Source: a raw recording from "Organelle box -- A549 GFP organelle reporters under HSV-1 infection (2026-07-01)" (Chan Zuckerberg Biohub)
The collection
Live A549 human lung adenocarcinoma cells, each well carrying one GFP-tagged organelle marker, are filmed uninfected or infected with mCherry-tagged herpes simplex virus 1 (MOI 3), on a spinning-disk confocal. With this marker there are 9 uninfected fields (well A3) and 16 infected fields (well B3). Fields of one well may overlap and are not independent replicates.

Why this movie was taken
It is one uninfected control field from well A3. Top left: GFP-tagged SLC3A2, a plasma membrane marker, as a maximum projection that may not span the cells' whole depth. Top right: label-free phase reconstructed from brightfield, one plane. Bottom left: the virus's mCherry channel, one plane; no virus was added here. Bottom right: Hoechst (DNA), one plane. There are only 7 frames, at 0, 3, 6, 9, 12, 15 and 18 h after virus was added to the infected wells; cells can move, divide or detach unseen between them. 0.351 µm per pixel. Contrast is fixed, fluorescence is shown with gamma 0.7 and the brightest parts can saturate. Bleaching, drift and focus are not corrected. The field was not chosen for what it shows and may be uneventful.

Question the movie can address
Without virus, what happens over 18 h to the cells, their SLC3A2 signal and their nuclei, as a baseline for the infected fields?

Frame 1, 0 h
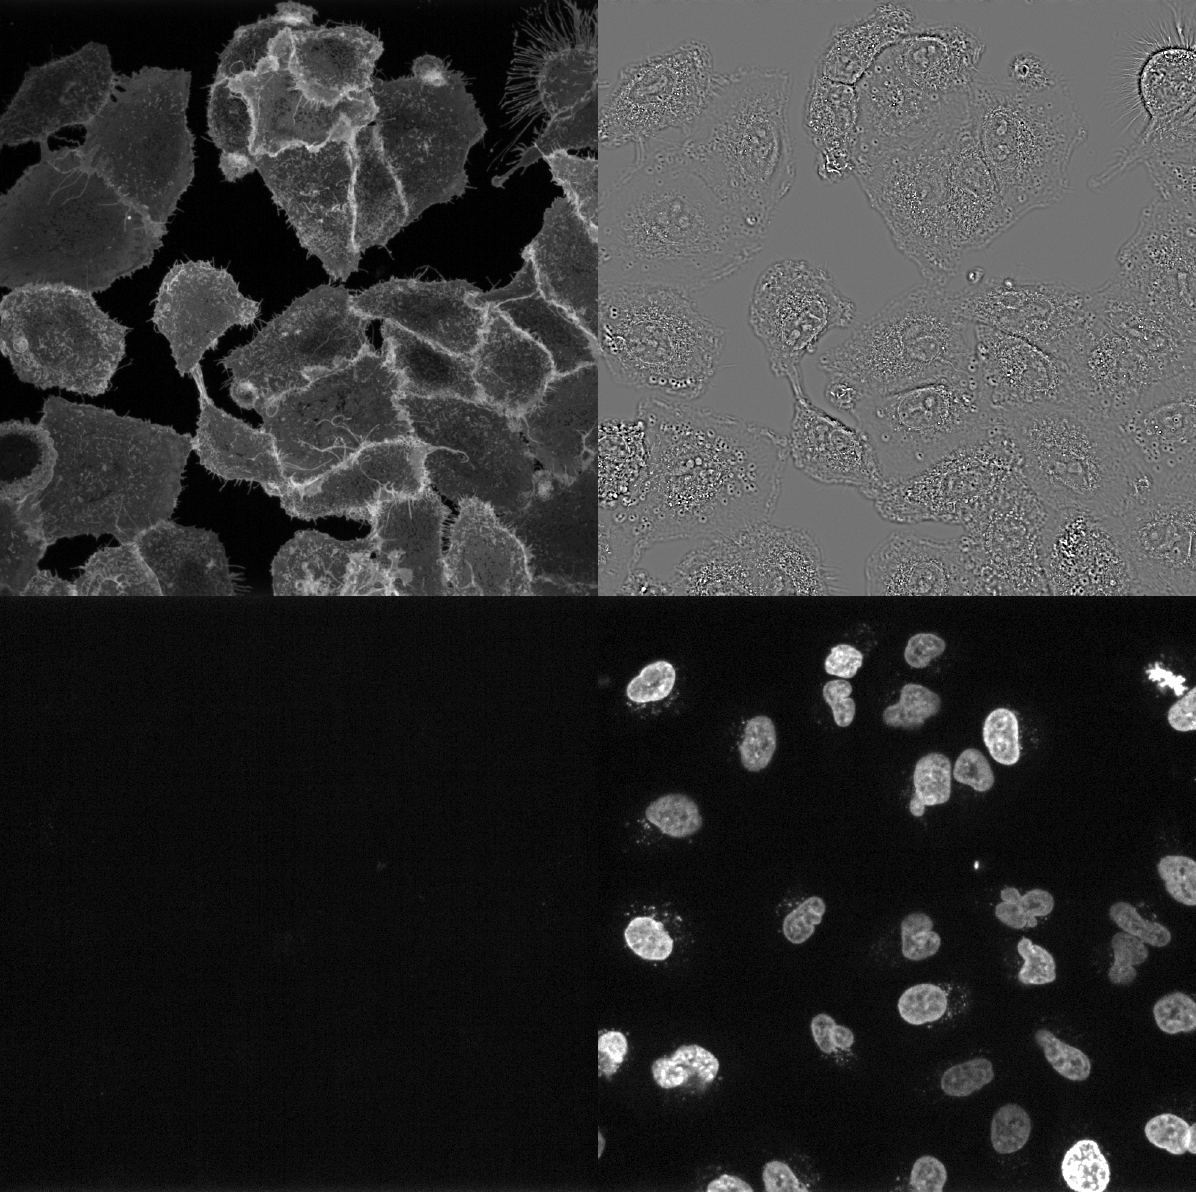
These are A549 lung adenocarcinoma cells, an epithelial line that grows in adherent, loosely organised islands. SLC3A2 (CD98 heavy chain) is a single-pass glycoprotein that, from other work, carries amino acid transporters such as LAT1 to the plasma membrane and associates with β1 integrins, so its GFP tag outlines the cell surface. Without virus, the field tests how growth, movement, division and imaging alone change that surface and the nuclei, the baseline against which infected cells must be judged.

At 0 h the population is subconfluent and growing. SLC3A2 covers whole cells and their fine surface protrusions, and is strongest along cell-cell contacts, where two membranes meet and stand upright, so projection adds their signal; this need not mean enrichment. Its level differs among cells, probably through uneven expression and cell height. One cell at the upper right is in mitosis: it has rounded up, retraction fibres radiate from it, and its chromosomes are condensed into an irregular, plate-like mass, consistent with prometaphase or metaphase. Most other nuclei are in interphase, yet several are lobed or notched and one carries a bud, so irregular nuclei exist here without infection. Hoechst puncta beside some nuclei are probably dye in lysosomes or mitochondrial DNA. The mCherry channel is essentially dark, as expected.

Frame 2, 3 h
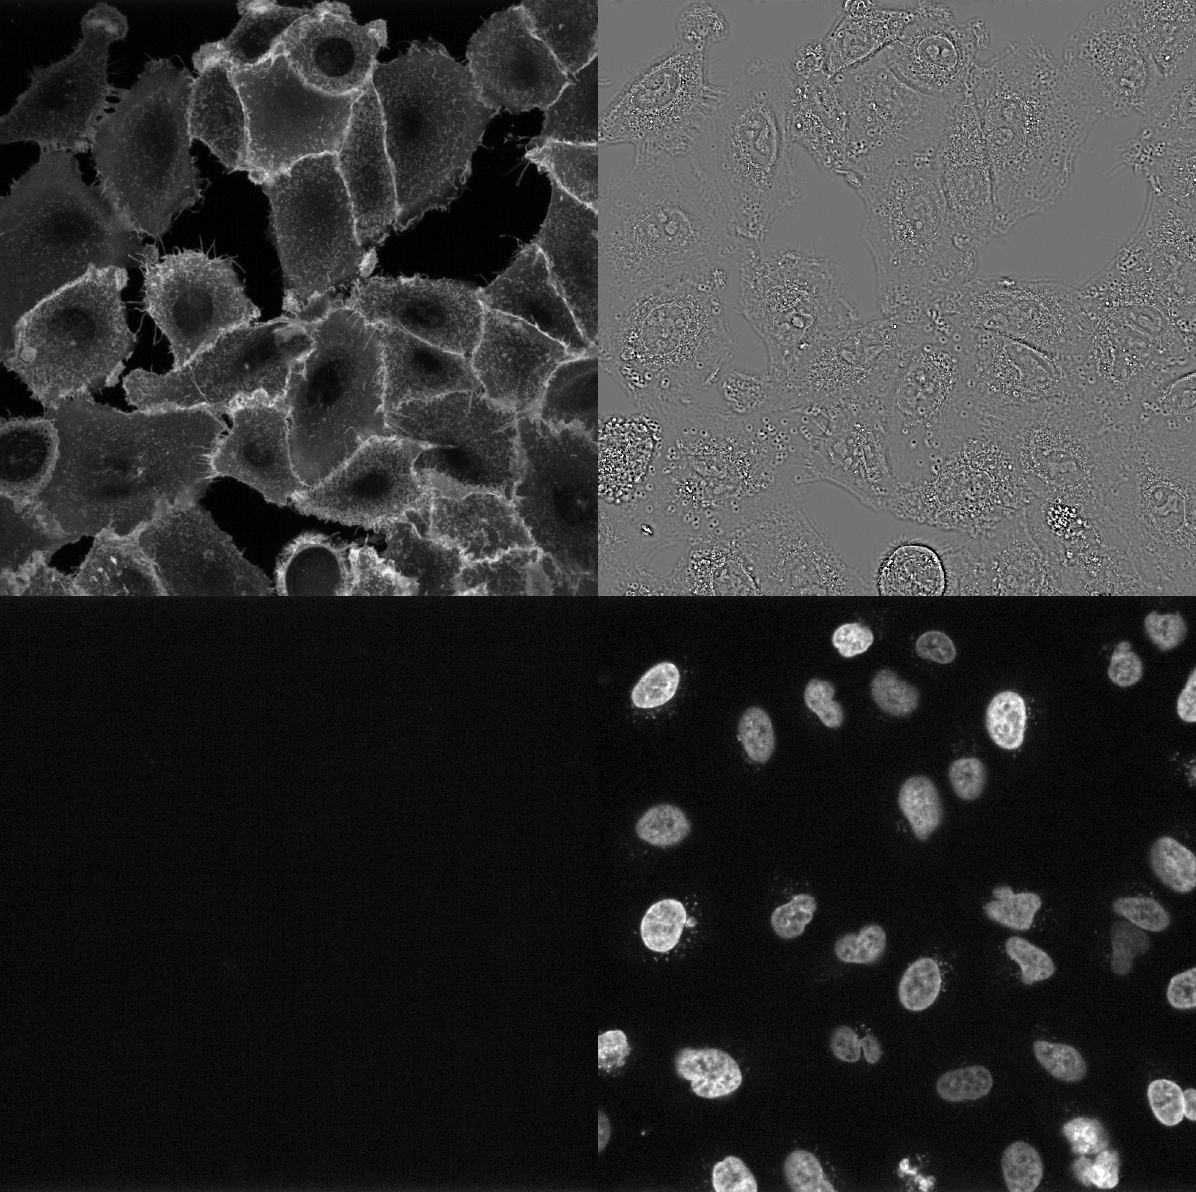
The uninfected cells keep cycling and migrating. The mitotic cell at the upper right is gone; two flattened cells sharing an SLC3A2-lined contact now lie there, each with an interphase nucleus, one with a small bud. They are probably its daughters, though anaphase and cytokinesis fell between frames. At the lower right, a cell with one large, bright interphase nucleus at 0 h has been replaced by two neighbours with bright, lobed nuclei and an SLC3A2 boundary between them. It probably divided within this interval too, leaving misshapen daughter nuclei. Near the lower edge, another cell has rounded up with clumped, condensed chromatin, so it has entered mitosis.

Elsewhere, cells spread and rearrange: the two cells joined by a thin tether have pulled in or lost it, and neighbours now extend into some of the gaps. The budded nucleus in the upper island now merely tapers, so nuclear shape is changeable without virus or depends partly on the optical plane.

SLC3A2 still lines contacts, but cell centres now show dark ovals matching nuclei; its signal there falls from about 0.7 to 0.4 of that elsewhere in the cells. The projection probably misses more of the upper membrane than at 0 h, so this need not mean marker loss. mCherry remains dark.

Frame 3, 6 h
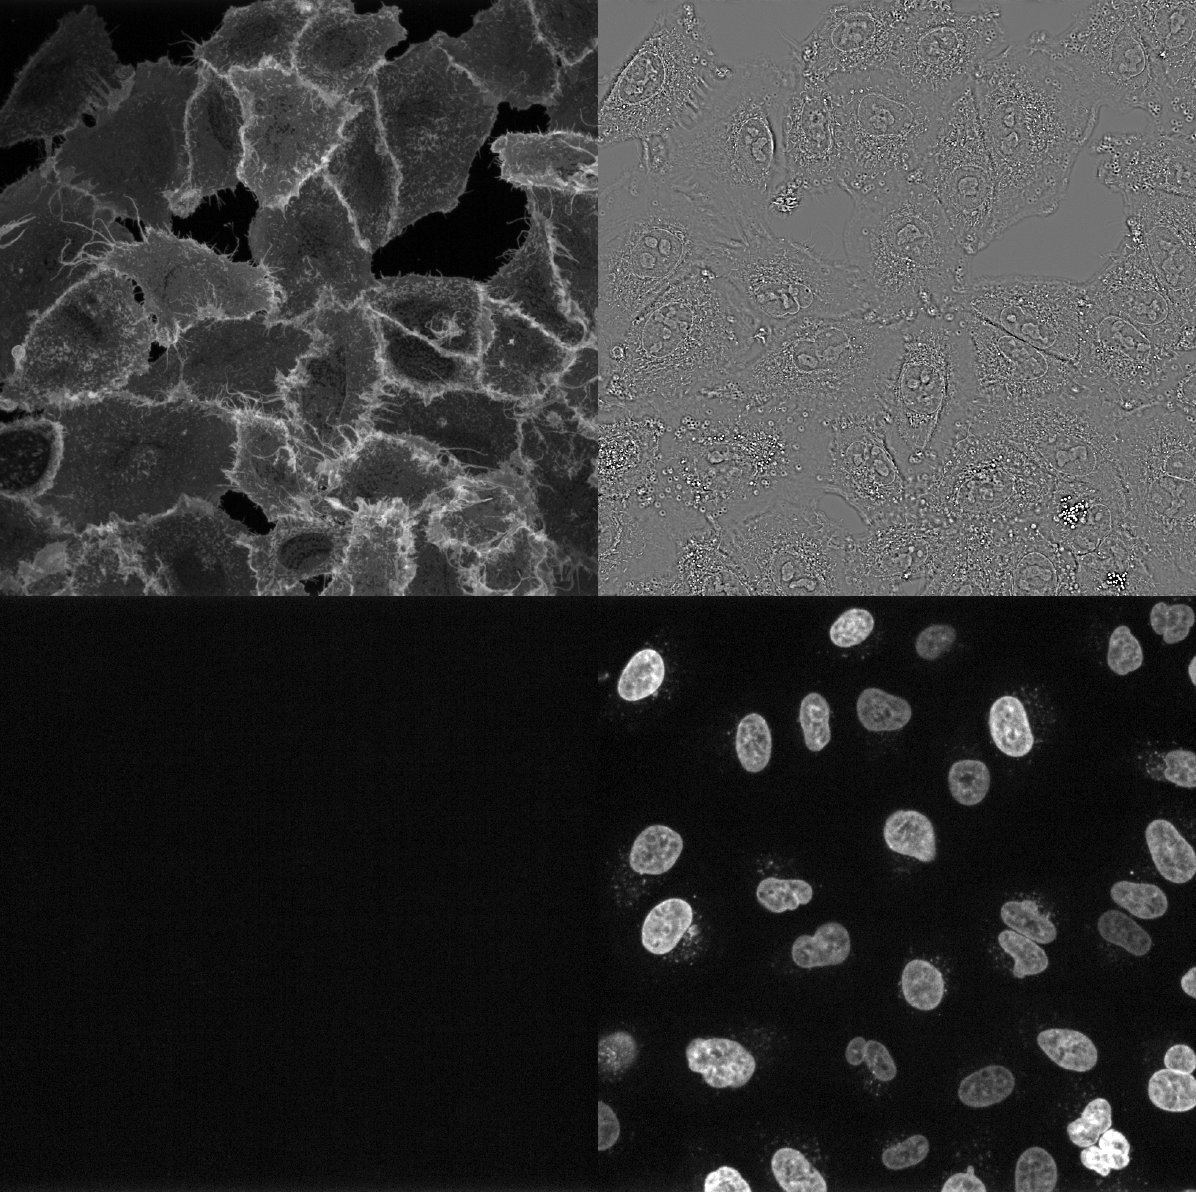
The uninfected population keeps dividing and spreading. The mitotic cell at the lower edge is no longer round; two flattened cells with interphase nuclei, one budded, lie near its place and are probably its daughters, though the division itself was missed. Neighbouring cells extend protrusions and form new SLC3A2-lined contacts, narrowing the central and lower-left gaps, while the large upper-right gap persists. Long SLC3A2-positive fibres on some cells are probably filopodia or retraction fibres left by moving edges.

Two nuclei right of centre now nearly touch, but an SLC3A2 boundary runs between them and both were present at 3 h, so cell movement, not division, brought them together. Several nuclei look smoother, whereas the nucleus with a smaller companion keeps that form, so some irregularity is lasting.

SLC3A2 again covers many cell centres. This supports incomplete depth coverage at 3 h rather than marker loss; sharper Hoechst texture also suggests focus shifted. mCherry remains dark.

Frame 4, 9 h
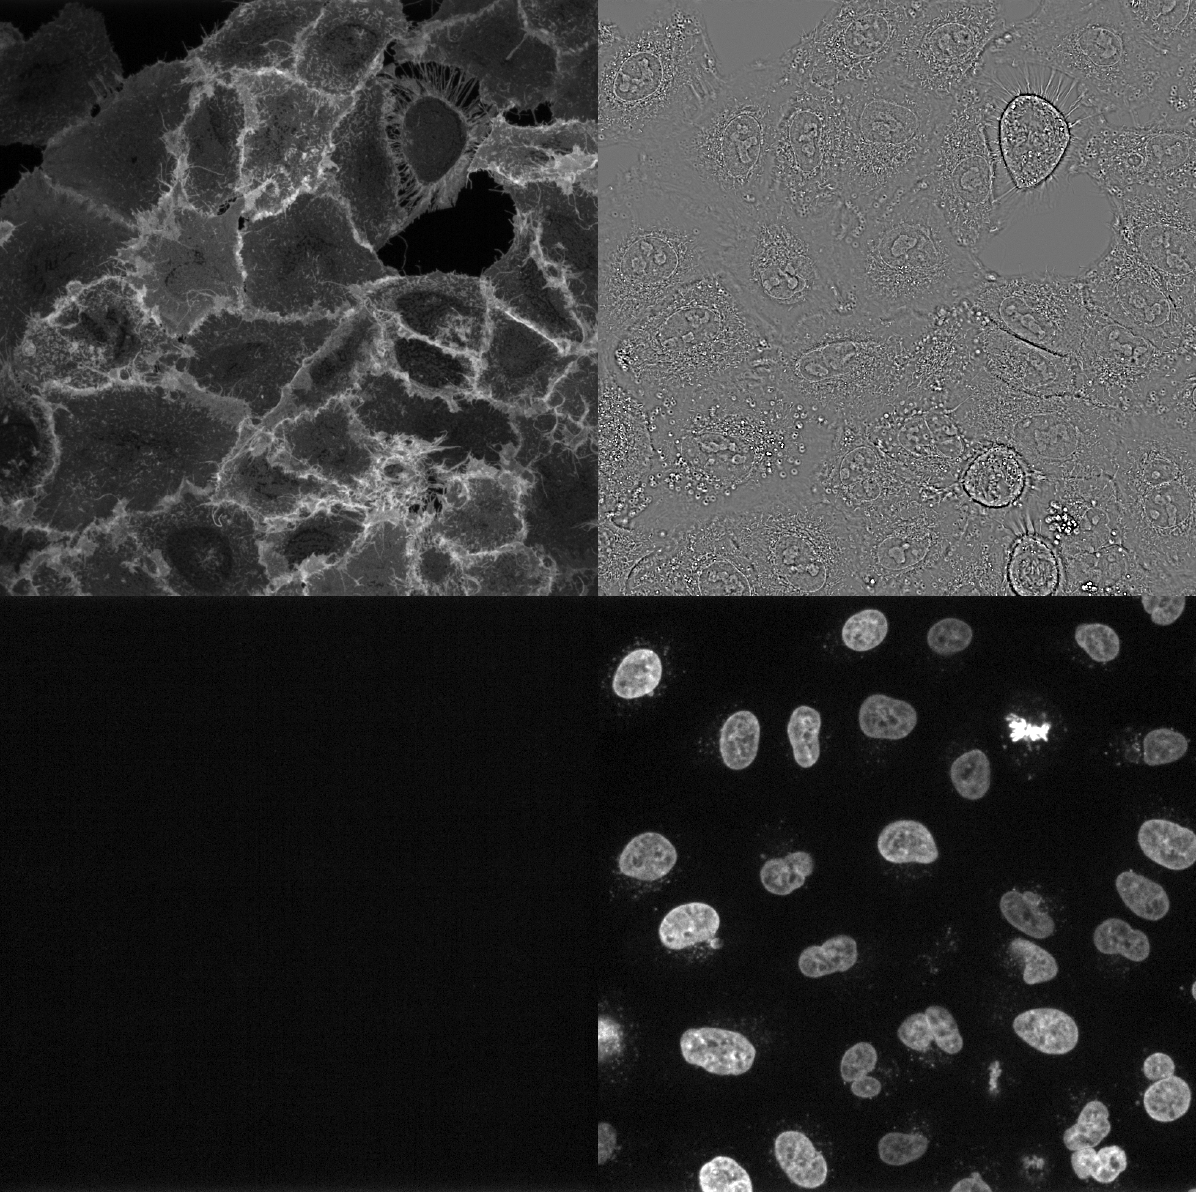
Division dominates this interval: three cells that had flat, interphase nuclei at 6 h are now rounded in mitosis, so the uninfected population is still proliferating. In the upper-right cell, condensed chromosomes form a ragged plate, consistent with prometaphase or metaphase. SLC3A2-lined retraction fibres radiate from its contracted body towards its former footprint; from other work, these fibres keep mitotic cells anchored and guide respreading. Of the two lower-right cells, one has a narrow plate, probably metaphase seen edge-on, while the other's chromatin is faint, probably because much of it lies outside the Hoechst plane. Rounding alone is therefore not evidence of infection; condensed chromosomes identify its mitotic form.

Between divisions, spreading cells have closed the central and lower-left gaps, making the SLC3A2-lined contacts nearly continuous there; the upper-right gap is smaller but remains. A central nucleus has probably moved downward and now looks deeply cleft, although two overlapping nuclei are possible. mCherry remains dark.

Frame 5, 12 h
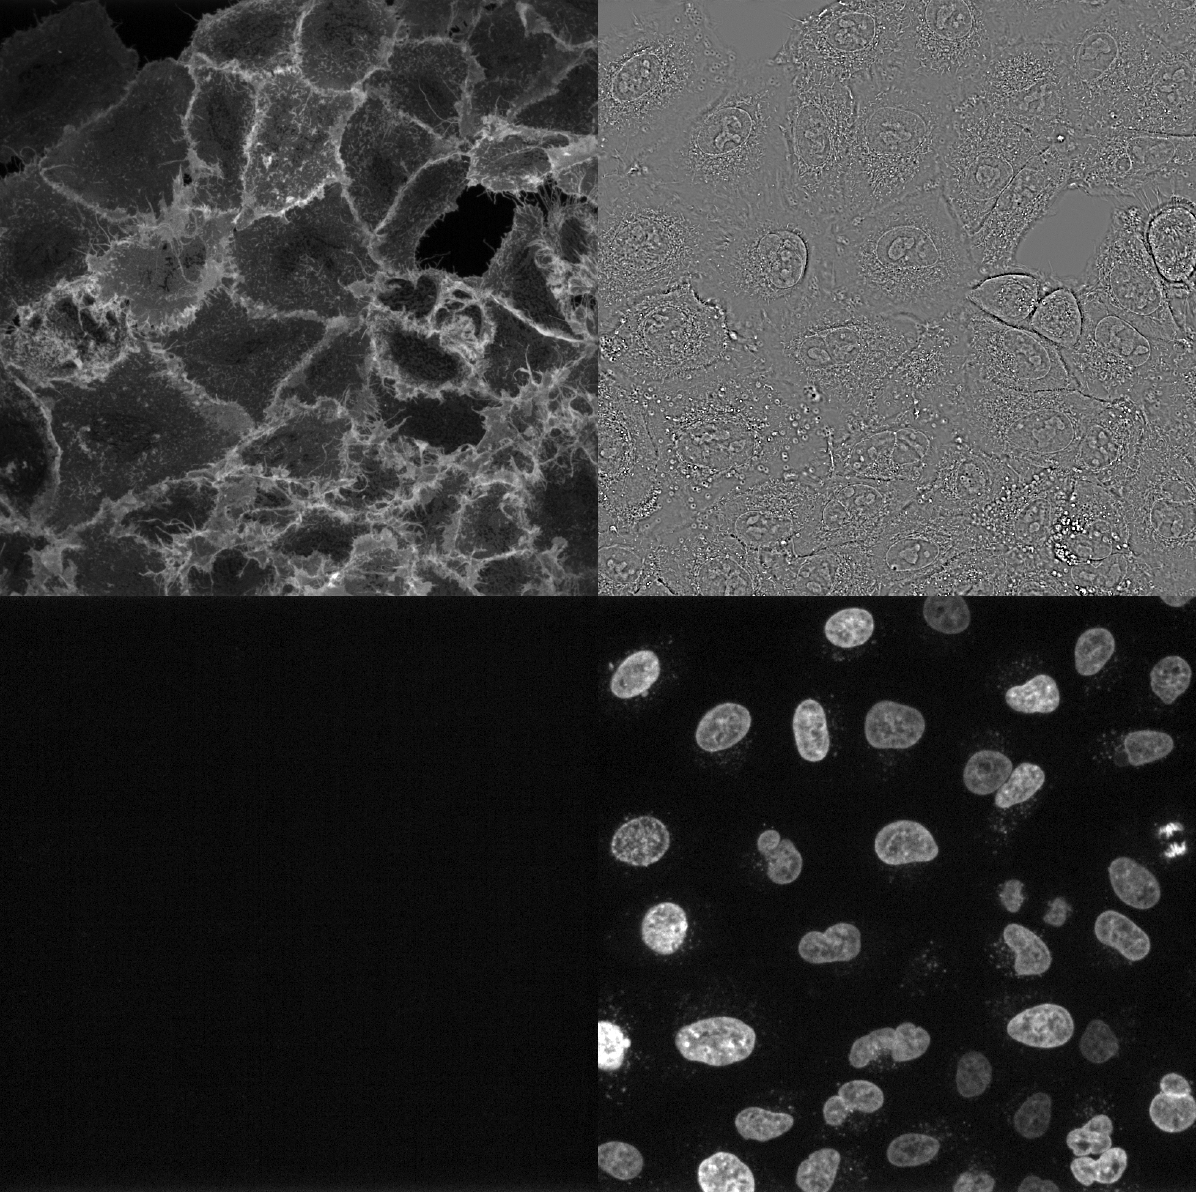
The uninfected cells have finished one set of divisions and begun another. The three cells rounded at 9 h are gone; paired interphase nuclei now lie near each site, probably their daughters. In the upper right, one likely daughter spreads along the remaining gap, narrowing it. A fourth division probably began and ended unseen: near the lower-left edge, one nucleus of about 310 µm² at 9 h has given way to two of about 200 µm², with a cell boundary between them and roughly half its Hoechst signal each. Two new divisions are caught in progress. Right of centre, a cell that was in interphase at 9 h now appears as two domed cells with a boundary between them and small, condensed chromatin masses, consistent with telophase and late cytokinesis; it therefore entered and nearly completed mitosis within 3 h. At the right edge, a rounded cell holds two separated chromosome masses, probably in anaphase.

SLC3A2 marks folded membrane over the telophase pair and many ruffles and fibres across the crowded lower half, probably from respreading and overlapping cells, though a depth shift could contribute. Lobed and paired nuclei persist, while the nucleus left of centre now shows a more distinct bud. mCherry remains dark.

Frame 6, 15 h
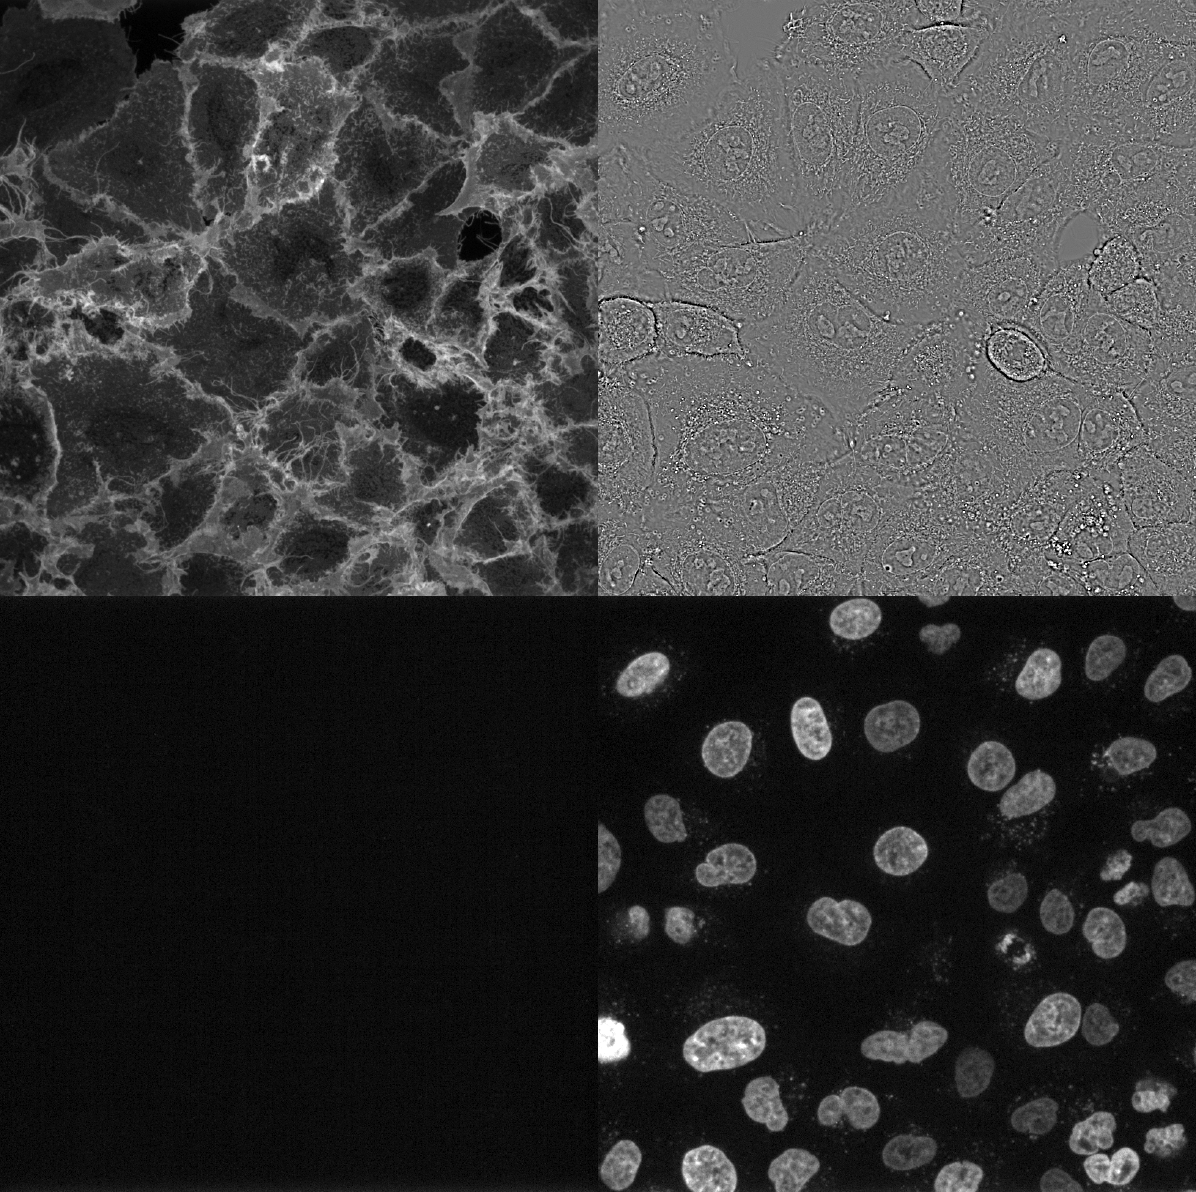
The uninfected cells are still dividing, and the crowded layer is closing over its last openings. Both divisions caught at 12 h have finished: the telophase pair now has smooth interphase nuclei, while the anaphase cell has become two domed daughters with small, coarse nuclei, typical of chromatin still decondensing. Similar pairs of small nuclei at the left edge and top edge sit where single interphase nuclei lay at 12 h, so these cells probably divided entirely between frames. So, probably, did an upper-left cell, whose one nucleus is replaced by two smooth ones, and the lower-right cell that held a large nucleus with a small companion: two separate cells with coarse nuclei and no companion now lie there. An extra nuclear body therefore need not stop division. Right of centre, a formerly notched nucleus has become a chromosome ring in a rounded cell, consistent with prometaphase or metaphase seen along the spindle axis.

SLC3A2 is dark over this mitotic cell although phase shows it is present, probably because its raised upper membrane lies outside the projection. Such holes are therefore not marker loss. The upper-right opening, empty in phase, has shrunk as cells spread around it. Budded and bilobed nuclei persist, and mCherry remains dark.

